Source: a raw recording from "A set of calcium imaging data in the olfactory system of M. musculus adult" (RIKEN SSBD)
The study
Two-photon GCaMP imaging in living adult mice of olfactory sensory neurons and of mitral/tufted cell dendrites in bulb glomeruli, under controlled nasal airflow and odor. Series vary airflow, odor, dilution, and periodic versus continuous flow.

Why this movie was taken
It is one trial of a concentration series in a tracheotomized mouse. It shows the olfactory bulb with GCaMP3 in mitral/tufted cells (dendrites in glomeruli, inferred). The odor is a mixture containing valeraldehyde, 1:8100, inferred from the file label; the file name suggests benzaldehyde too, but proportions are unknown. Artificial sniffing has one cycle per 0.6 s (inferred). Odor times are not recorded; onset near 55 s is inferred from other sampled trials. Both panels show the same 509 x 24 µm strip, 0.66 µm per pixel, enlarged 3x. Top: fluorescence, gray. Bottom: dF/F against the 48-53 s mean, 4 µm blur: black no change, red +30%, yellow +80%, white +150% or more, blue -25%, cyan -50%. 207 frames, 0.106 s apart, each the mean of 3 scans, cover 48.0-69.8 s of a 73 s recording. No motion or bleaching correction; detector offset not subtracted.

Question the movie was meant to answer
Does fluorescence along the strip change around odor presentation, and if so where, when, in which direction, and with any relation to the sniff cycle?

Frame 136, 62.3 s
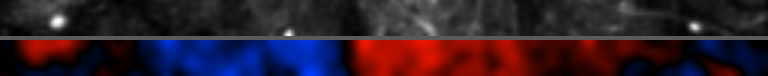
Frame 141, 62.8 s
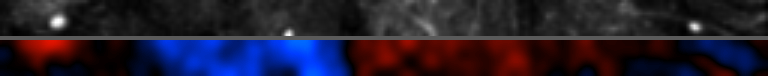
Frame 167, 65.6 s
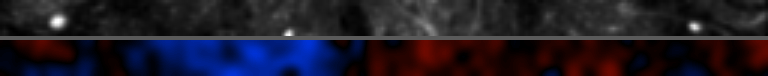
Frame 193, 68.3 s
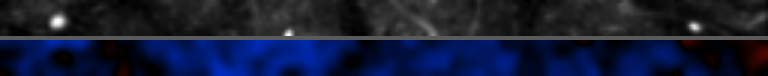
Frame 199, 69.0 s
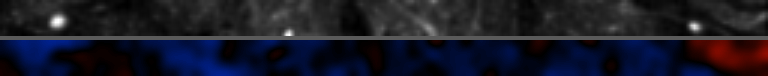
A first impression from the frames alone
After odor, two adjacent glomerulus-sized territories settle on a flat floor near -20%, lose their airflow pulse, then recover level and pulse together. Seen: both territories cross baseline at 61.8-61.9 s and lie almost flat at about -18 to -21% from 62.8 to 64.2 s while neighbors keep pulsing every 0.6 s. Level and pulse then return together by about 69.7 s. The floor is nearly equal although odor peaks differed (about +100% versus +130%). Inference: an equal, pulse-free floor looks more like removal of a tonic airflow-driven component, with tufts close to silent, than like an after-hyperpolarization scaled to prior excitation. If so, about a fifth of resting fluorescence here reports ongoing airflow-driven activity. Adapted sensory axons and shunting periglomerular inhibition both remain possible. The unsubtracted detector offset makes the equality of the floors uncertain.

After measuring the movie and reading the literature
After odor, two glomeruli go flat and pulse-free
After a strong odor response, two glomeruli in one mouse's olfactory bulb lost their rhythmic airflow signal and stayed dimmer than at rest for a second or more, in both trials examined, probably because their output-cell dendrites had nearly fallen silent; why is not known.

What could not be tested comes first: no no-flow or odor-free trial, no detector offset, no axon imaging and no inhibition block were available, so the cause is untested. All evidence is two territories, two trials, one mouse, decoded from display movies.

Mitral/tufted dendrites in this strip carry a small 0.6 s pulse at rest, presumably from airflow. Two adjacent glomerulus-sized territories answer the odor most strongly. As the response ends they pass through rest at 61.8-61.9 s and stay at -0.19 and -0.21 from 62.8 to 64.3 s. Their pulse falls to noise, lower than in any pre-odor window, while four other territories keep pulsing. The gray panel alone agrees. Averaging and blur were identical everywhere and cannot remove the pulse in only two places; motion, focus and absorption do not fit. Two details need correction: the pulse returns ahead of the level, and the last return coincides with a field-wide rise.

The second movie shows a pulse-free state below rest in the same 2 of 2 territories, but starting while odor is probably still on. Does each territory reach a fixed floor, as silence would predict? After alignment and normalisation, the floors are 169 vs 165 and 199 vs 197, though prior excitation differed 2- and 7-fold. Only the second territory really tests this: its resting level differed by 15% between trials and its floor by about 1%. The first territory's resting level barely changed. The result survives every normaliser tried, but only within about 6%. Against it, that same territory is already pulse-free at -0.045 and drifts to -0.079; stray light from a brightening neighbor explains only part. Pulse size over level above the floor is similar at rest and in odor in the main movie, but not in recovery or in the second trial.

Near-silence of the tufts remains the best reading, at about 65%. Adapted or blocked sensory axons are somewhat favored by the late rebound at 1:900 and by PMC8059884, the nearest paper opened, where mitral/tufted suppression usually follows reduced glutamate. Complete inhibition would look the same in calcium. That the lost component is airflow-driven rather than spontaneous is inference, and its size is anywhere from 19% to about 40% of rest.

Suppression below rest, its dependence on ongoing activity, and airflow-driven resting calcium are known. What is left is a modest new case: a pulse-free plateau, with one territory reaching nearly the same absolute level twice. The probable source paper could not be opened; its Figure 6/S6 may already plot these traces. Offset-subtracted floors over the whole series, beside a no-flow trial, would decide.

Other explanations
R1. Inhibition (GABA or dopamine, at tufts or axon terminals, or granule cells) silences the tufts. About 35%. For: local to the strongly excited glomeruli, lasts seconds. Against: would have to be nearly complete; PMC8059884 found M/T calcium suppression nearly always matched by lower glutamate, in other conditions. Not tested here.

R2. After-hyperpolarization or undershoot graded with excitation. About 12%. Against: B's dip is 2.7 times smaller in the second trial, which a graded undershoot would also predict from its smaller excitation (0.70 vs 4.81 dF/F·s); only the absolute-floor comparison in B, 1 territory, speaks against it, plus A, whose dip is similar (-0.17 vs -0.19) after 2.4-fold less excitation. A fully silencing hyperpolarization would look like silence.

R3. Artefact (motion, focus, absorption, GCaMP pH). About 5%. Against: no shift, C, D, E and G do not drop, bright body loses too little; pH alone would not remove the pulse (inference).

R4. Bleaching or drift. Under 3%: local and recovering.

R5. Airflow failure. Under 3%: neighbors keep the pulse.

(R1 and the axon-drive cause overlap with near-silence; these are causes, not exclusive shares.)

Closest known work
Nearest opened: PMC8059884 (passages read). Glutamate onto M/T dendrites with artificial inhalation; suppressed responses in 7.2% and biphasic in 3.5% of glomerulus-odor pairs; M/T calcium suppression usually matches lower glutamate, attributed to OSN adaptation, receptor inhibition or loss of tufted drive; inhalation coupling falls with concentration. Same: excitation then fall below rest, weaker pulses. Left as new: a pulse-free plateau in two adjacent glomeruli, and in one of them (B) nearly the same absolute level in two trials despite different resting levels.

PMC6597857 (passages read): M/T suppression is visible only when pre-odor fluorescence is high, so depth depends on baseline activity. Differs: phasic, single cells, 0.25 Hz, GCaMP6f.

PMC13116878 (passages read): resting glomerular calcium is partly airflow- and OSN-driven; TTX defines a non-active level. Differs: awake, Twitch-2B, no brief post-odor silence in the passages read.

PMC4585128 (passages read): glomerular habituation after 30 s odor, attributed in its abstract to reduced peripheral input.

PMC7335155 (passages read): mixture suppression in OSNs; no post-odor floor in passages read.

PMC6397952 (passages read): M/T spikes sensitive to concentration decrements.

PMC8275716 and PMC5517565: opened by word search; nothing matching. Economo 2016 (PMC6474342) and Díaz-Quesada 2018 (PMC5830510) are not open. Lecoq 2009 and Inagaki 2020 known only as citations in a check.

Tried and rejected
- '-20% is a fifth of resting fluorescence': only the least depth; the offset allows about -0.40.
- 'Level and pulse recover together': the pulse leads; the end point overlaps a field-wide rise.
- Equal floors of A and B within one trial as evidence of silence: weak; in the second trial they differ (-0.17 vs -0.08).
- My first wording that both territories show a fixed absolute floor: narrowed to B, since A's resting level hardly changed between trials.
- Constant pulse/level ratio as a law: fails in recovery and for B in the second movie.
- Flatness in the second trial: B drifts while pulse-free.
- Sub-tile agreement (floor ratio 0.99±0.03) is not independent replication; tiles share movie, normaliser and blur, and A's tiles alone give 0.975-0.984.
- Motion, focus and absorption: rejected.
- Brief pulse-poor dips elsewhere (D 55.5-56.7 s main; G 55.0-55.8 s second movie): too short to count.
- Processing: 3-scan averaging (0.106 s) and 4 µm blur cannot selectively remove a 0.6 s pulse in two territories while neighbors, processed identically, keep it. Blur and scattered light can mix neighboring levels. The choice of 48-53 s as baseline sets the apparent depth but not the loss of pulse. The excerpt ends at 69.8 s, so full recovery is unseen.

